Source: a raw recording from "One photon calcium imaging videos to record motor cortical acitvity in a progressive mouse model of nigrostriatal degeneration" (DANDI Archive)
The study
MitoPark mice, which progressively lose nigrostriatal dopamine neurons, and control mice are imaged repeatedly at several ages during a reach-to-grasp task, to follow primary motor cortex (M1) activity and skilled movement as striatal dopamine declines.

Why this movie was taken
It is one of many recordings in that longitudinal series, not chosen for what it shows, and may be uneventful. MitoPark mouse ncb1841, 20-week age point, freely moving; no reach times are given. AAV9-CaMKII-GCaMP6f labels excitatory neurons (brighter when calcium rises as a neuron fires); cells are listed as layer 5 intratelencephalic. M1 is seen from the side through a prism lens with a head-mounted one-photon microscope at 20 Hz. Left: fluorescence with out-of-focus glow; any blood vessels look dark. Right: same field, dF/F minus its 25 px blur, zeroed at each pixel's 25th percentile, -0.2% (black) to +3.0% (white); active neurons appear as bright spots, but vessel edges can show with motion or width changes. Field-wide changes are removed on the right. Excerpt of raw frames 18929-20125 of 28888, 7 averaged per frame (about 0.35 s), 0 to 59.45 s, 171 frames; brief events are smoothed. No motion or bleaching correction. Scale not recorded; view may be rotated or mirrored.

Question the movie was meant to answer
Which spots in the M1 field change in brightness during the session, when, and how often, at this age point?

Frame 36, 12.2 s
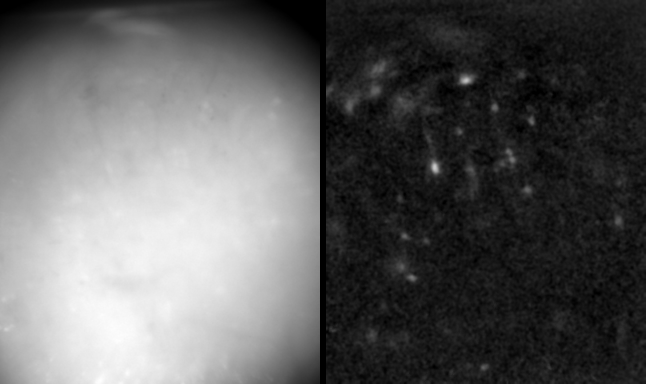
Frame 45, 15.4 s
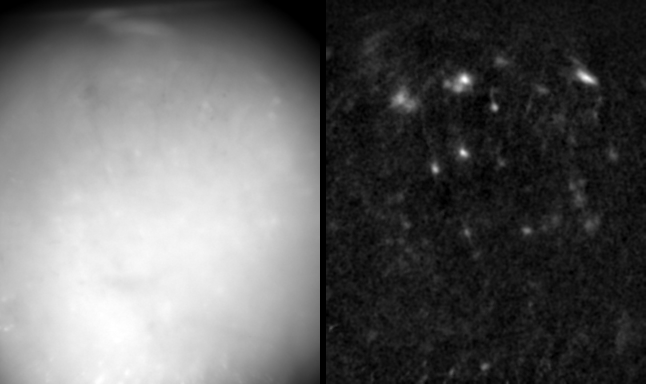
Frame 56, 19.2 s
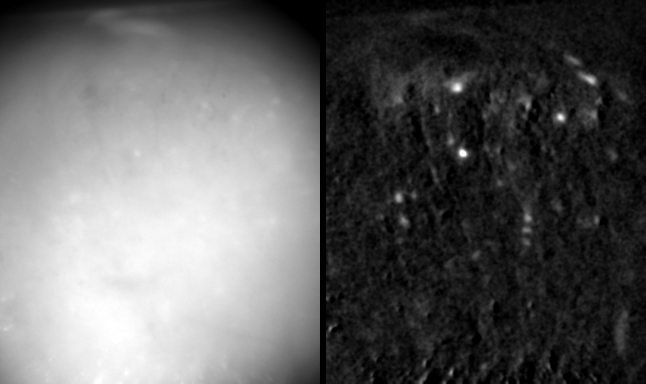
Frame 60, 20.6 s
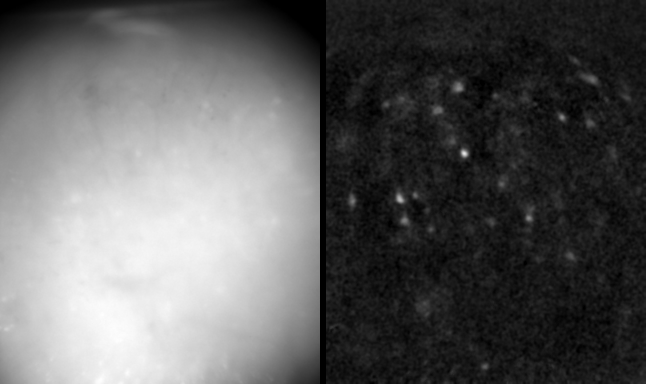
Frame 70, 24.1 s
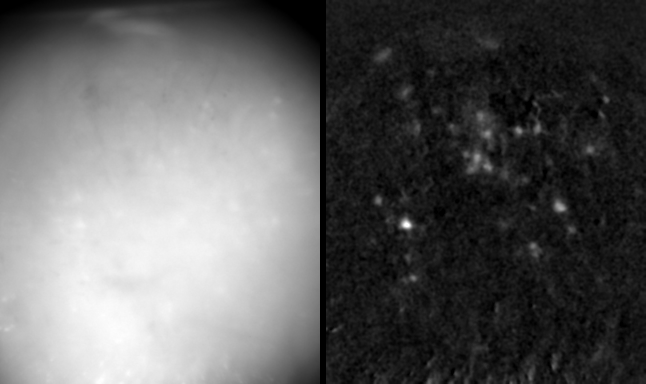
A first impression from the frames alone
The same small mid-field group of neurons appears to be co-active again at about 12, 37 and 44 s. The notes treat these as separate events, or list one recurring soma. Across the close-ups, the same arrangement returns at nearly the same places: an upper soma plus two close cells deeper to it. At 11.9-12.2 s the pair and nearby cells are lit and the upper soma is faint. At 37.1-37.4 s the upper soma, the pair and a fourth cell are lit. At 44.1 s the upper soma leads and only the pair accompanies it. One or two pair members are also lit at 13.3-16.8 s without an obvious upper soma. Elsewhere the active set changes constantly, so repeated partial reactivation suggests a local assembly with shared input or connections. The leading cell differs each time, so this is not a fixed sequence. Chance overlap of often-active neighbours, or shared out-of-focus glow, remains possible. The link to dopamine loss is unknown.

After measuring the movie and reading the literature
Three neighbouring motor cortex cells flash together thrice
In one minute of recording from a parkinsonian mouse, the same three neighbouring spots, most likely neurons, brightened within about two seconds of each other on three occasions, the uppermost spot first each time, but three repeats are too few to call it a dedicated circuit.

First, what cannot be settled: the clip holds three joint events in 59 s, with no reach times and no demixed full recording, so neither an assembly nor its cause can be established.

The first reader proposed that a mid-field group (an upper soma, a tight pair and a fourth cell) is co-active at about 12, 37 and 44 s with a changing leader. Three spots do recur. U, A and B return at nearly the same positions with soma-like widths. They join in 3 of 4 U events, 3 of 4 A events and 3 of 3 B events, and appear in the left panel, B only weakly at 37 s. Image shift stays at or below about 1 px. Each also fires apart from the others, so they are most likely separate neurons.

The description needs correcting. The fourth cell does not belong: D has one slow event peaking at 36 s, and the spot near it at 13 s is a different source. At 12 s the group is staggered over nearly two seconds, and the pair at frame 36 is mainly A and another cell. The leader does not change: U rises first in 3 of 3. But the lead over A is only one to two averaged frames, and one cell leading all three has a 1/9 chance.

Evidence is mixed on a local assembly. For it, this movie has more co-active near pairs than a position shuffle gives (21 against 13, P=0.02), and the triplet survives a null preserving field-wide rate (P=0.02-0.04). Against it, the triplet vanishes at a 3-frame window, the wider windows were chosen after seeing the data, the near/far ratio is not above the rate-preserving null, and the co-event index for neighbours is no higher than for distant pairs. None of five other movies has such a triplet, while 0.2-0.55 are expected by chance across six. Crosstalk could inflate near pairs. Distant cells also re-join each other more than rate predicts (P=0.004), and the episodes fall at busy moments (P=0.015). I favour shared bout-wide recruitment with chance proximity, at about 55%, over a local group, at about 30%. A behavioural cause is inferred, and a link to dopamine loss is untested.

The source paper, PMC13252005, reports pairwise IT correlations that do not differ between groups; the parts read describe no such triplet. The nearest study opened, PMC9620742, found no neighbour clustering in layer 5B. Recurrent ensembles are well known (PMC8376248). What is left as new is one three-cell example, worth a check in the full recording.

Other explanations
(1) Local assembly by shared local input or connections (about 30%). FOR: the position-shuffle and rate-preserving results above; U/A/B is the only such triplet among 187 sources. AGAINST: absent at +-3 frames (0 triplets; windows widened after seeing the data); near/far pair ratio not above the rate-preserving null (P=0.14-0.41); two onset detectors found no >=3 triplet, though they missed A's 44 s rise; neighbour co-event index 0.66-0.93 of null at 8-35 px against 1.04-1.13 beyond; trace triplets with r>=0.35 20 against null mean 9.9, maximum 24; the null means of the six movies sum to about 0.2 (+-4) or 0.55 (+-5) such triplets, and one was found. In other movies the near/far ratio is raised in 1 of 5 (other2, P=0.02), not in the remaining four. The position shuffle can be inflated by optical crosstalk or one cell split into two sources, and mechanism is untested.
(2) Coincidence without common drive (about 10%). The pre-picked trio has P=0.001-0.013 under the rate-preserving null, uncorrected for selection.
(3) Shared glow, crosstalk or motion (about 3%). U is about 30 px away, widths are spot-like, time courses differ, shifts are small. A may contribute to B's weak 37 s event; without it the full trio has 2 events, not 3.
(4) U as a dendrite of A or B (about 2%): a faint streak at frames 106-107 and 127, but U fires alone at 21 s and B at 13 s after U.
(5) Dopamine loss: not testable from one clip.

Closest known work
Nearest opened: PMC9620742 (in part): mouse M1 layer 5B PT and IT neurons in a push/pull lever task; neighbouring neurons did not show correlated activity or spatiotemporal clustering. Same area and IT class; differs in task, and this movie shows a weak neighbour excess in some tests. What is left as new is one three-cell example only.
PMC8376248 (opened in part): ensembles recur within and across sessions in layer 2/3 visual cortex, tested against circular shifts, in much longer data.
PMC13252005 (opened in part): source paper; pairwise IT synchrony unchanged, no triplet.
PMC10601372 (opened in part): layer 5a IT neurons stably encode a learned movement; not small neighbour groups.
PMC6757377 (abstract only): corticospinal functional ensembles.
PMC3689151 (abstract only): repeating multineuronal sequences in hippocampal slices.

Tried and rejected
Motion and single-glow explanations largely rejected. Four-cell grouping and changing leader rejected. Two onset detectors found no >=3 triplet but missed A's 44 s event; the peak detector recovers the trio. My earlier statement that neighbours show no excess was too strong: near pairs sharing >=2 events exceed shifted nulls (7 vs 2.1, P=0.007; 17 vs 5.8, P=0.003) and position shuffles. Tracking to 16 weeks gave no convincing match.

